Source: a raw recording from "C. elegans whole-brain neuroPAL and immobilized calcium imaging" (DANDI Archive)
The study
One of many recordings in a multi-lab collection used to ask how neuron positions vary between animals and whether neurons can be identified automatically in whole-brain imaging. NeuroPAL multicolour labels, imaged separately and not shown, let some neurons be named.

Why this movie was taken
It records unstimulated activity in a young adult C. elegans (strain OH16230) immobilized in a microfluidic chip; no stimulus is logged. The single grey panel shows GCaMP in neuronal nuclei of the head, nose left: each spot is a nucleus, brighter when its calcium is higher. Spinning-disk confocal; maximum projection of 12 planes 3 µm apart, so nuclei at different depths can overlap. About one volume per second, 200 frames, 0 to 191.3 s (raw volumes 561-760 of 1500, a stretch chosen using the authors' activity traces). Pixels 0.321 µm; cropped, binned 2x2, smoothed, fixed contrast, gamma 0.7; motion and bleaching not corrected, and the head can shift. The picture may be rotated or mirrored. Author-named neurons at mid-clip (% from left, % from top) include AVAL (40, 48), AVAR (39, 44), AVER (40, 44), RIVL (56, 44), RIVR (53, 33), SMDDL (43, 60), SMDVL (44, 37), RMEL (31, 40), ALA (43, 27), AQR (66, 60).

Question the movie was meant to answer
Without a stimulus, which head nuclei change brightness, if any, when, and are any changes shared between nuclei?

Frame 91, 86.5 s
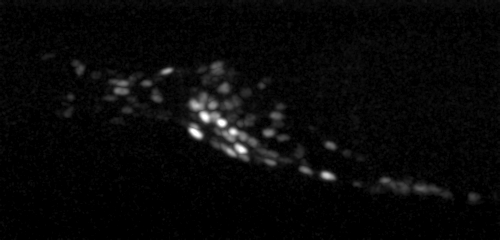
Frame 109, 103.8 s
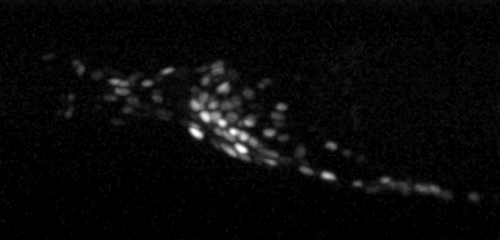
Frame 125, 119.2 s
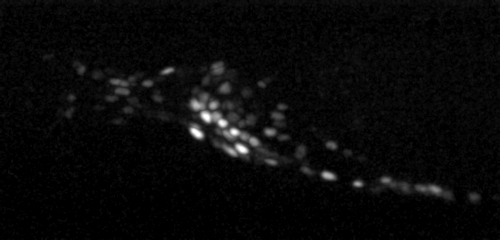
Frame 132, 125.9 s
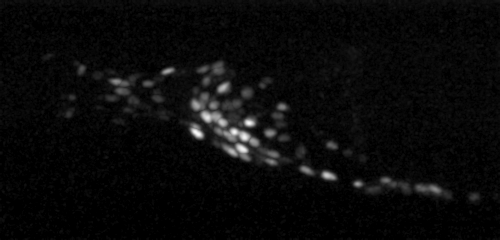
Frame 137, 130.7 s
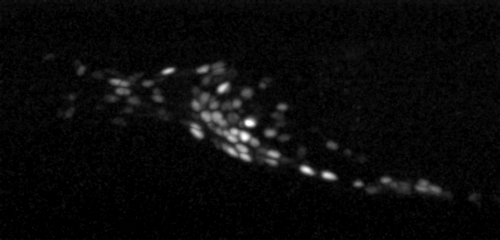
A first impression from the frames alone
Aborted switch: turn-like and opposing neurons rise, AVA and a recruit dip, then the reversal-like state recovers. The mid-group neuron and a ventral partner peak near 106 s while AVAL dims slightly and the recruit behind it loses about half its signal. By 108.6-111.5 s both recover and the mid-group neuron fades. Neighbours hold position. RIVL and SMDVL then decay slowly instead of reversing abruptly. This partial excursion shows the two states are not strictly all-or-none and may expose the boundary between them. Published work on AVA activation aborting turns makes competition plausible, but no cause is visible here.

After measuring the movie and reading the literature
Worm brain briefly leaves reversal state, then returns
In one immobilized worm, the head neurons once began to leave the activity pattern linked to backward movement, much as in the two completed switches of the same clip, but turned back after about five seconds, a kind of event already described as a failed switch in earlier recordings.

What could not be tested comes first: the depth of each nucleus in 3D (only a projection is available), cause (no perturbation), behaviour (the worm is held), and whether the states are truly graded. Everything below rests on one event beside two completed switches.

While this immobilized worm was in its reversal-like state, with AVAL and a chain of ventral cells bright, the network began to leave it at frames 107-108 and came back. The first reader's observation is real. The mid-group nucleus rose from 5 to 71, its partner from 14 to 72, RIVL from 8 to 24 and SMDVL from 20 to 40; AVAL fell from 65 to 51 and the recruit from at least 82 (clipped) to 41. AVAL recovered within a few seconds, the recruit only in part. Median changes of the two groups (+0.52, -0.16) exceed those of nine control windows (at most +0.10, -0.10), although counts of cells alone do not separate well. Image shift is at most 0.35 px. Single neutral cells do fluctuate, 15 of 22 by over 5%, but without a common direction.

For three frames the event resembles the two completed switches as much as they resemble each other (0.96 and 0.91, against 0.92), then shrinks. Most cells do not get all the way: 4 of 21 forward-group and 0 of 9 reversal-group cells reach 80% of their full change. Faster cells get further (rho -0.77 in forward cells; not significant in reversal cells), as an ordinary switch cut short would give. A two-state model leans to near-full depth for 6 s but fits 5 of 12 cells badly. So brief-and-full and truly partial remain open, and 'not strictly all-or-none' or an exposed boundary is not shown. 'Turn-like' is unsupported for the mid-group cell, which stays on for tens of seconds after both switches; its slow fade is its usual one. Competition between RIV/SMD and AVA is untested.

Three of three other animals show a similar opposite-sign excursion, but only one has AVAL to give the direction (335 clipped to 236 and back), they last longer, and no null was run there. Clips were chosen for large shared changes, so frequency is unknown. Projection, clipping and smoothing blunt the sizes, especially the recruit, V1 and V2, but would not by themselves produce opposite changes that match a real switch.

The event is already described: PMC7862714 reports reversal bouts in immobilized worms that enter the forward state 'but then fail', and proposes similar tests; PMC6624016 defines backing bouts with forward gaps of 10 s or less. The record is silent and the source paper could not be read. What is left is one clean worked example.

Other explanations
1) Truly partial excursion (graded states) versus brief full exit blurred by slow calcium decay: two versions of the explanation above, not separated; I lean to brief exit at about 60:40. For partial: AVAL goes 0.50/0.46 of the way, and the model over-predicts dips in reversal cells. For brief: speed dependence of depth, and mid-group 0.88/1.06.
2) Z-shift, motion or projection overlap: about 3%. Opposite signs across cells from x=203 to 371 and the match to real switches argue against; the 3D test asked for cannot be run on a projection.
3) RIV/SMD competing with AVA, AVA winning: untestable here; no perturbation, and order is not resolved at 1 Hz.
4) Trigger cell at (231,115), up 7 to 23 at frames 104-107: precedes this event and 0 of 2 completed switches, but also peaks at frames 23 and 153; one coincidence cannot be called a trigger.
5) 'Turn-like' label for the mid-group cell: not supported; it stays high about 25 s and over 60 s after the two switches, unlike a brief turn cell. Its identity is unnamed.
6) Slow decay as a special feature: not supported; mid-group half-time is 5 frames here, 6 and 5 at the two other offsets.

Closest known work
Nearest: PMC7862714 (opened in passages). In immobilized worms, spontaneous reversal bouts 'begin in a reversal state, move into a forward motion state but then fail, and return to a reversal state several times in succession'; modelled as 'incomplete or unsuccessful switching', PCA trajectory in Fig 4D (caption read, figure not seen); proposes AVB/RIB and SMD/RIV manipulations. Same: immobilized preparation, phenomenon, PCA reading, proposed test. Differs: other animals, several failures in succession (one here), no cell-by-cell comparison with completed switches in the passages read. Left as new: only that comparison, in one event.
PMC6624016 (opened): defines backing bouts as backing separated by forward states of about 10 s or less in immobilized worms, with dwell-time distributions. Same class and duration; differs in being statistical.
PMC7338056 (opened): mutual inhibition of backward and turning modules and RIV feedback ending reversals; mechanism untested here.
PMC8570696 (opened): RIM stabilises reversals and forward runs.
PMC11326294 and PMC13246447 (not opened): neural sequences in turning.

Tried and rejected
Pulse model with shared onset: misaligned, median R2 at best 0.27; replaced, still negative R2 in 5 of 12 cells. First trace extraction in the other movies ran out of memory, redone. Claim 'neutral cells are flat' rejected: only their median is. Claim 'fast cells reach full amplitude' narrowed to 4 of 21 forward-group cells. Cell counts alone as proof rejected after null windows (the windows at frames 63 and 65 are still relaxing after a switch). My earlier 'under 0.15 px' shift corrected to 0.35 px whole-frame. A unique precursor was looked for; (231,115) and (116,81) rise first but are active at unrelated times.

